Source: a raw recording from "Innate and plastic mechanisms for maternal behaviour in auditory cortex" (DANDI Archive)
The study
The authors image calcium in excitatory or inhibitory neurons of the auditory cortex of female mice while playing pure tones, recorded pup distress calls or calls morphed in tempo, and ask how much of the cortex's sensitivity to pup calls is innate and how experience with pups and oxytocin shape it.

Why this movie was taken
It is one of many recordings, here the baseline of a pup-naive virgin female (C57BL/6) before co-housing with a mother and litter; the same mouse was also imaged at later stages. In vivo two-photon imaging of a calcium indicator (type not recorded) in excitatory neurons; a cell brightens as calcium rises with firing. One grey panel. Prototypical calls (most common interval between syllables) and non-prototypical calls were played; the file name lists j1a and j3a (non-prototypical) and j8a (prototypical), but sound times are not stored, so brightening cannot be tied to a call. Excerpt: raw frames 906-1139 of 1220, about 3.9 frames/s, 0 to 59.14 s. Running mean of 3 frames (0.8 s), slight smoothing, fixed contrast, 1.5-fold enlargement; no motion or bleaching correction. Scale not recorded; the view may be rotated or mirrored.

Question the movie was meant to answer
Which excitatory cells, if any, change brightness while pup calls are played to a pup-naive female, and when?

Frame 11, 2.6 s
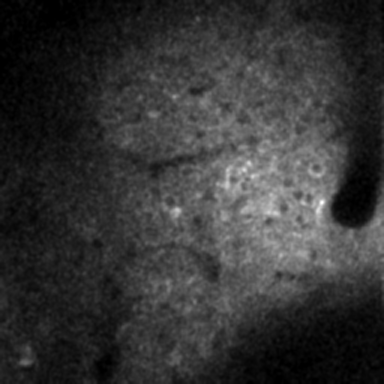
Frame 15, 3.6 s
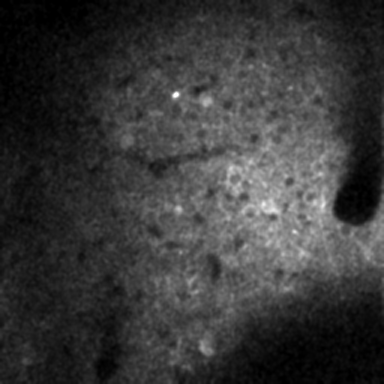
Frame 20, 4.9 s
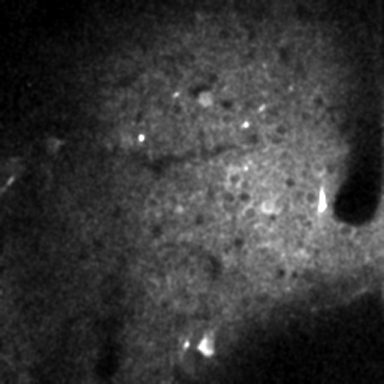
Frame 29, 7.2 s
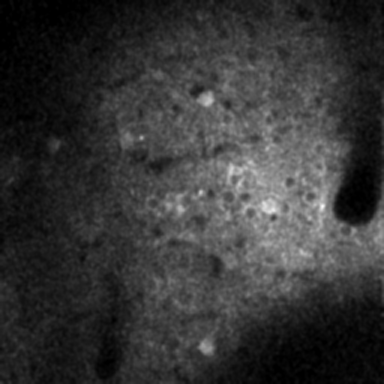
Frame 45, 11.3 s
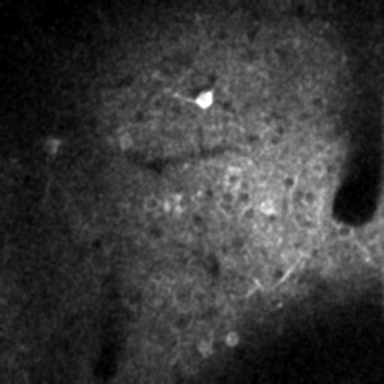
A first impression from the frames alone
One dendritic spot flares twice without a somatic burst, the second time about a second before the soma fires. Frames: the compact spot that is intense near 3.3 s and fading at 4.9 s lights again near 10.0 s. It sits, by eye, where the outer part of the tapering dendrite appears when the soma bursts at 11.3-11.8 s. During both flares the soma stays at its usual level. The notes describe the first spot and the 10.0 s bead separately and do not link them. Established knowledge: cortical dendrites can have local calcium events without somatic spiking. Inference: a hot spot on this dendrite may be driven by clustered input or a local regenerative event, and the second flare may belong to the input leading to the burst. A crossing neurite of another cell would look the same, and the first flare starts close to the focal slip.

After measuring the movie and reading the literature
Spot on a dendrite flares; owner unknown
A tiny spot lying on the image of a nerve cell's branch flashed twice while the cell body stayed quiet, but one flat image plane cannot show whether it belongs to that branch or to another fibre passing the same place.

What decides the claim could not be tested: a single plane cannot show which cell owns the spot, and there is no depth stack. The first reader's flashes are real; their meaning is open.

Seen, in one cell of one movie: a compact spot on the image of a dendrite flares twice at the same registered place, peaking near 3.3 s and 10.0 s. Neither flare has a somatic burst; the soma's step at the second is 1.7 sd of quiet steps, so a small transient remains possible. The soma fires 1.3 s after the second peak. The running mean cannot make this delay or the repeat.

Two facts favour another fibre. The spot in the first flare is about three times as bright as in the cell's own burst, yet the shaft beside it stays within noise, though the same shaft gains over 800 units in the burst. And overlap is cheap: 74 compact flashes in 59 s, with a random path of this length meeting one in 11% of placements.

Shape helps less than I first thought. The glow is stretched across the dendrite in both flares, but two control spots in the same frames lean in a similar sense and are as long. Split by side, one arm in the second flare is only 1.7 sd, so a one-sided spine is allowed. The apparent shift of the burst bead is what a bare shaft would give. I withdraw the last point and treat the axis as weak support.

The link to firing is weaker still. Only 1 of 4 somatic rises follows a flare, the larger flare led to no burst for about 8 s, and chance would place at least one of two flares before an onset 17-26% of the time. Cause is untested. Across four other movies, 9 cells with a traced process gave one isolated soma-silent flash and no flash-then-burst case.

I put a foreign bouton or neurite at about 65%, a spine or very short segment of this dendrite at about 28%, and the full claim, a local event feeding the burst, at about 7%. Soma-silent events in spines and branches are already in print (PMC6821494, opened), and branch-limited events are known in auditory cortex (PMC9233502, opened), so nothing new is shown. The source paper could not be opened; its abstract does not mention dendrites. The other 988 raw frames, or a depth stack, would be the next test.

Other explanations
Local event in a spine or very short segment of this dendrite: about 28%. For: position on the ridge, quiet soma, a silent shaft is expected for a spine. Against: brightness without any spread, chance overlap is common, axis (weak). Mechanism (clustered input, regenerative event) is untested.
Second flare as part of the input that makes the cell fire: about 7%, contained in the line above. 1 of 4 somatic rises (frames 45, 58, 108, 219) has a flare before it. In the 8 frames before the other three, the spot reaches at most 479, 328 and 296, against 1500 for flare 2; 425-479 before frame 58 is mildly raised, after an earlier burst. With onsets fixed, at least 1 of 2 random flares would fall in the 5 or 8 frames before an onset 17% or 26% of the time. The larger flare 1 was followed by no burst for about 8 s.
Back-propagated or weak somatic activity: about 5%. Soma step 1.7 sd, shaft 0.9 sd at flare 2.
Motion, focus or processing artefact: about 2%. Same registered place twice, outlasts the slip; two neighbouring spots appear only later, by frame 18.

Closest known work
Nearest opened: PMC6821494 (Kerlin 2019, passages). Same: activity limited to single spines or branches with a quiet soma, in mouse cortex. Differs: soma and dendrite followed in 3D in motor cortex; most dendritic events coincide with global ones and independent ones are rare, rarer in L2/3 than in L5 tufts. Left as new here: nothing demonstrated; only one unproven pairing of a flare with a later burst.
PMC9233502 (passages opened): L2/3 dendrites of auditory cortex in anaesthetised mice; sound-evoked events occasionally limited to one branch. Same area; no pre-burst spot.
PMC6664352 (review, passages opened): boutons and dendrites both give calcium transients, and interpretation is hard when only one compartment is seen.
PMC6974354 (abstract in search only): mostly coupled soma and dendrite in V1 layer 5.

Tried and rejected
Withdrawn after checking: the bead offset as evidence against the dendrite; the claim that arms on both sides exclude a spine. Weakened: the axis argument, since control spots lean in a similar sense.
Tested without support: focus slip as full cause; shaft spread; a partner structure sharing both flares (scattered peaks up to 0.87 in frames 1-43, little power with two smoothed events). The automatic spot counter missed flare 2, so flash counts are lower bounds.
Beads at about 15-17 s up-left of the spot roughly line up with the dendrite and accompany a somatic rise; ownership was not tested.
Processing: a 3-frame mean (0.8 s) plus 0.9 px smoothing blurs onsets by about a frame and widens spots, but cannot create two flares 6.6 s apart at one place or a 1.3 s lead. Clipping limits the flare-1 peak; unclipped later frames give the same axis. The excerpt holds 232 of 1220 frames, so how often the spot flares without a burst in the rest is unknown, and this selection could make one pairing look special. Projection in depth is the one process that could produce the apparent dendritic position.

